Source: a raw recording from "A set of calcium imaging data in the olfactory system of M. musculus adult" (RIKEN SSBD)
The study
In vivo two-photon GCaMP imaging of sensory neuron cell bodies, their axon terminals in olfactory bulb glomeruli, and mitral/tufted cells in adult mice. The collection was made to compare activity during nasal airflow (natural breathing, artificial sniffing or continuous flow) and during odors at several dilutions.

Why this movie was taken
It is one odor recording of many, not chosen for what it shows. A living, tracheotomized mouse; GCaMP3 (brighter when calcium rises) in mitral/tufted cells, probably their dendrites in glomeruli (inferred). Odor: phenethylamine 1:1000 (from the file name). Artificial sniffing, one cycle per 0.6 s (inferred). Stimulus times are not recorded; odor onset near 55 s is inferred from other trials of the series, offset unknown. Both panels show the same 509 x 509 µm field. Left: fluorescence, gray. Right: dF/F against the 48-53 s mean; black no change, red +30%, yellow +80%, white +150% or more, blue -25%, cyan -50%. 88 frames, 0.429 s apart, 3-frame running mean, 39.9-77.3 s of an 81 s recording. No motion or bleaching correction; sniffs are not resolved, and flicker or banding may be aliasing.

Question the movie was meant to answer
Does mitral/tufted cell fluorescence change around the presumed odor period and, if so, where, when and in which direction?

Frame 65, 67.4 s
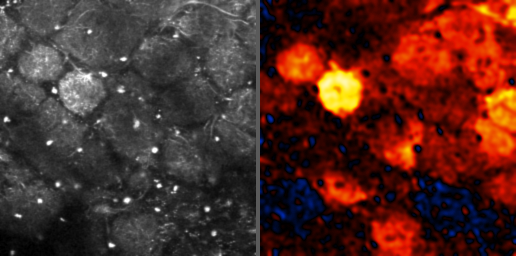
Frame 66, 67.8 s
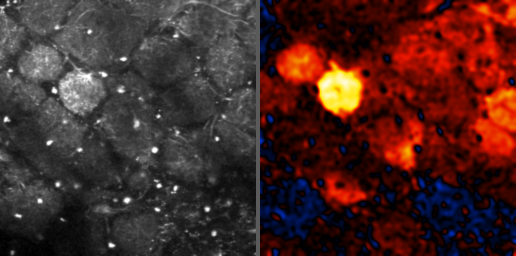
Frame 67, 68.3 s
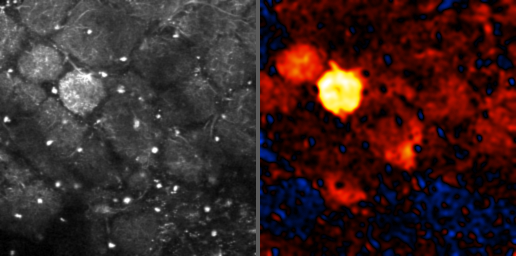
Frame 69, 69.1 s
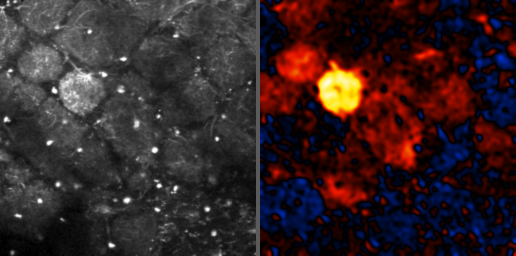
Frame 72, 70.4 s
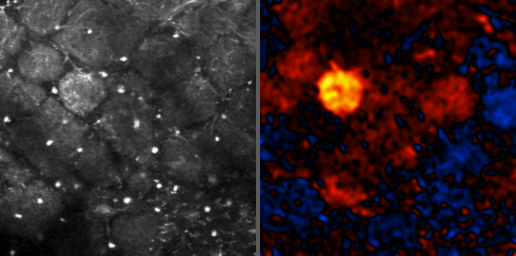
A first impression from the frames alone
A glomerulus nearly silent during odor becomes active as its neighbors shut off: a candidate offset response. Frames: this tuft stays near baseline while its neighbors exceed +60-130%, and its core is lowest, just at or below zero, around 59.7-61.0 s. It then fills its own outline to about +17% as the neighbors collapse (67.4-68.3 s), stays raised beside suppressed glomeruli until 76.0 s, and is gone at 77.3 s. The notes use it mainly as a control against drift, but its time course is close to the inverse of its neighbors'. Known: periglomerular and short-axon cells can carry inhibition within and between glomeruli. Inference: odor may have delivered weak excitation masked by lateral inhibition, which showed when inhibition lifted. A slow, low-affinity receptor input or true offset firing of sensory neurons would look similar. The slow fade to about +10% at 72 s does not prove release from inhibition.

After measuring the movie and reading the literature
Glomerulus brightens as the odor response ends
In 3 of 3 recordings of the same field, one smell-processing unit in the mouse olfactory bulb stays weak while its neighbors respond to an odor and is brightest just after they shut off, but in one recording it starts brightening several seconds early, so the shut-off cannot be its only trigger.

The brightening is real in 3 of 3 trials, though marginal in one. The proposed cause, release from inhibition by neighbors, is untested. The tests it needs (GABA block, imaging of sensory input, changed odor duration, odor-free trials) cannot be run on these files, and one result goes against its simple form.

During the odor, active neighbors rise by 39-192% at their peak, while this glomerulus reads about +6 to +16% until late in the odor. Much or all of the early part can be spilled light: the onset signal falls smoothly from the surrounding ring to the center, allowing at most 12-15% leakage. The raw trace never drops below its pre-odor level, so suppression of this glomerulus is not shown.

As the neighbors collapse (below half by 68.2 s in all trials), the glomerulus fills its own outline and outlasts them by several seconds. After leakage correction it goes from +6% to +16%, +6% to +24% and +16% to +42% in trials 1, 2 and 3, with all four quadrants rising each time. Leakage has the opposite sign. Drift and focus changes are small, and three-frame averaging shifts timing by only about 0.4 s. Two of three trials exceed the 99th percentile of random disks; trial 1 does not.

Checking turned up a second region, at the top left, that dips slightly during odor and steps up at 68-69 s in 3 of 3 trials. OFF responses therefore occur in this field away from the active neighbors.

The main evidence against a simple mirror of the neighbors comes from trial 3. There the glomerulus climbs from about 64 s, some 3-4 s early, while neighbor traces match across trials (correlation 0.997-0.998) and the second region keeps its usual timing. Fading inhibition, slowly growing input, or a very sensitive receptor active as odor thins would all fit. I favor inhibition outlasted by weak or lingering excitation, at about 40%.

The phenomenon is known. The nearest paper opened, PMC13066794, describes ON and OFF M/T glomeruli in awake mice and suggests release of inhibition; PMC8474650 counts OFF-only and ON-plus-OFF glomeruli at 2/500 and 28/500. What is left as new is growth across repeats with an earlier start. It rests on one glomerulus and three trials of assumed order, and the second OFF region grows little.

The source paper could not be opened, so whether it plots this glomerulus is unknown. The decisive step is to vary odor duration and dilution while imaging sensory input to this glomerulus, with interleaved odor-free trials. A rise that follows odor end at every duration without matching input would support release from inhibition.

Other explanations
1. High-affinity glomerulus with a non-monotonic concentration response that lights up as concentration falls through its preferred range (about 20%). FOR: slow fade (tau about 4-6 s); other glomeruli also outlast the odor; increasing-then-decreasing M/T glomeruli are common (PMC11908152). AGAINST: would need concentration to fall during the trial 3 odor period, which the matched neighbor traces do not suggest. Untested: no dilution series opened.
2. Slow build-up of its own excitation, cut off at odor end rather than triggered by it (about 20%; strongest for trial 3). FOR: trial 3 ramp from about 64 s, shallow climb in trial 2; slow facilitating glutamate input exists (PMC8059884). AGAINST: in trial 1 the rise starts at 67.1-67.7 s; in trial 2 it stays at its maximum about 2 s after the collapse. Untested: odor duration was not varied in the files opened.
3. Sensory-neuron OFF firing or release from receptor antagonism (about 10%). AGAINST: in PMC8474650 OSN input glomeruli lacked the complex output dynamics. Untested: no input recording here.
4. Artefact (about 5%). Spillover has the wrong sign. Drift is sub-pixel; a small focus change exists (spot contrast 3-7%) but recovers only 2-3% at offset, and an upper silent ROI changes by at most 0.02 at offset. The 3-frame mean can shift timing by about one frame (0.4 s), not by 3-4 s, and cannot make a rise confined to one outline.
5. Spontaneous event (about 5%): plausible for trial 1 alone, not for all three.

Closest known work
NEAREST: PMC13066794 (passages opened): M/T dendrites in glomeruli, two-photon, awake mice; distinct ON and OFF glomeruli, anticorrelated, attributed tentatively to release of inhibition; post-odor information lasts longer after repeated presentations, possibly accumulating hysteresis. SAME: silent-to-active at offset, active neighbors below baseline after. DIFFERS: GCaMP6f, awake, 5-s odors, other odors; the passages read report no rise before odor end. LEFT AS NEW: only the early start and growth across three trials of assumed order.
PMC8474650 (opened): M/T glomeruli with OFF-only responses in 2/500 measurements, ON plus OFF in 28/500, polarity change on repetition in 18/500 (excited first, suppressed later). DIFFERS: growth here is toward excitation.
PMC3578271 (passages opened): juxtaglomerular OFF cells whose latency follows stimulus duration, the test missing here.
PMC6397952 (passages opened): M/T cells selective for concentration decrements.
PMC4219419 (passages opened): mitral off-responses occur occasionally.
PMC11908152 (passages opened): non-monotonic M/T glomeruli; basis of rival 1.
PMC8059884 (passages opened): slow and prolonged glutamate input; basis of rival 2.

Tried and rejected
- Strong annulus subtraction (0.3-0.7) makes a dip of about -0.1 to -0.45 during odor, but onset data cap the coefficient near 0.12-0.15, so the dip is made by the subtraction and is not evidence of inhibition.
- Inverse relation to neighbors during the odor plateau: raw correlations +0.54, -0.36, -0.44 in trials 1-3; first-difference correlations +0.31, 0.01, +0.40. Not consistent.
- Gating by visible neighbor activity: neighbor traces nearly identical across trials while the corrected after-odor level differs about 2.7-fold. Rejected as sole cause.
- Small bump of the large (82,90) glomerulus at 67-69 s as support: within noise in trial 1, so not used for 3 of 3.
- Motion and focus as sources.
- Color display as source: the linearized gray panel gives the same result, and red values in the decoded panel follow broadly the same course.
- Local map correlation of 0.94-0.98 as proof of repetition: it is dominated by the neighbors' fall, so quadrant steps were used instead.

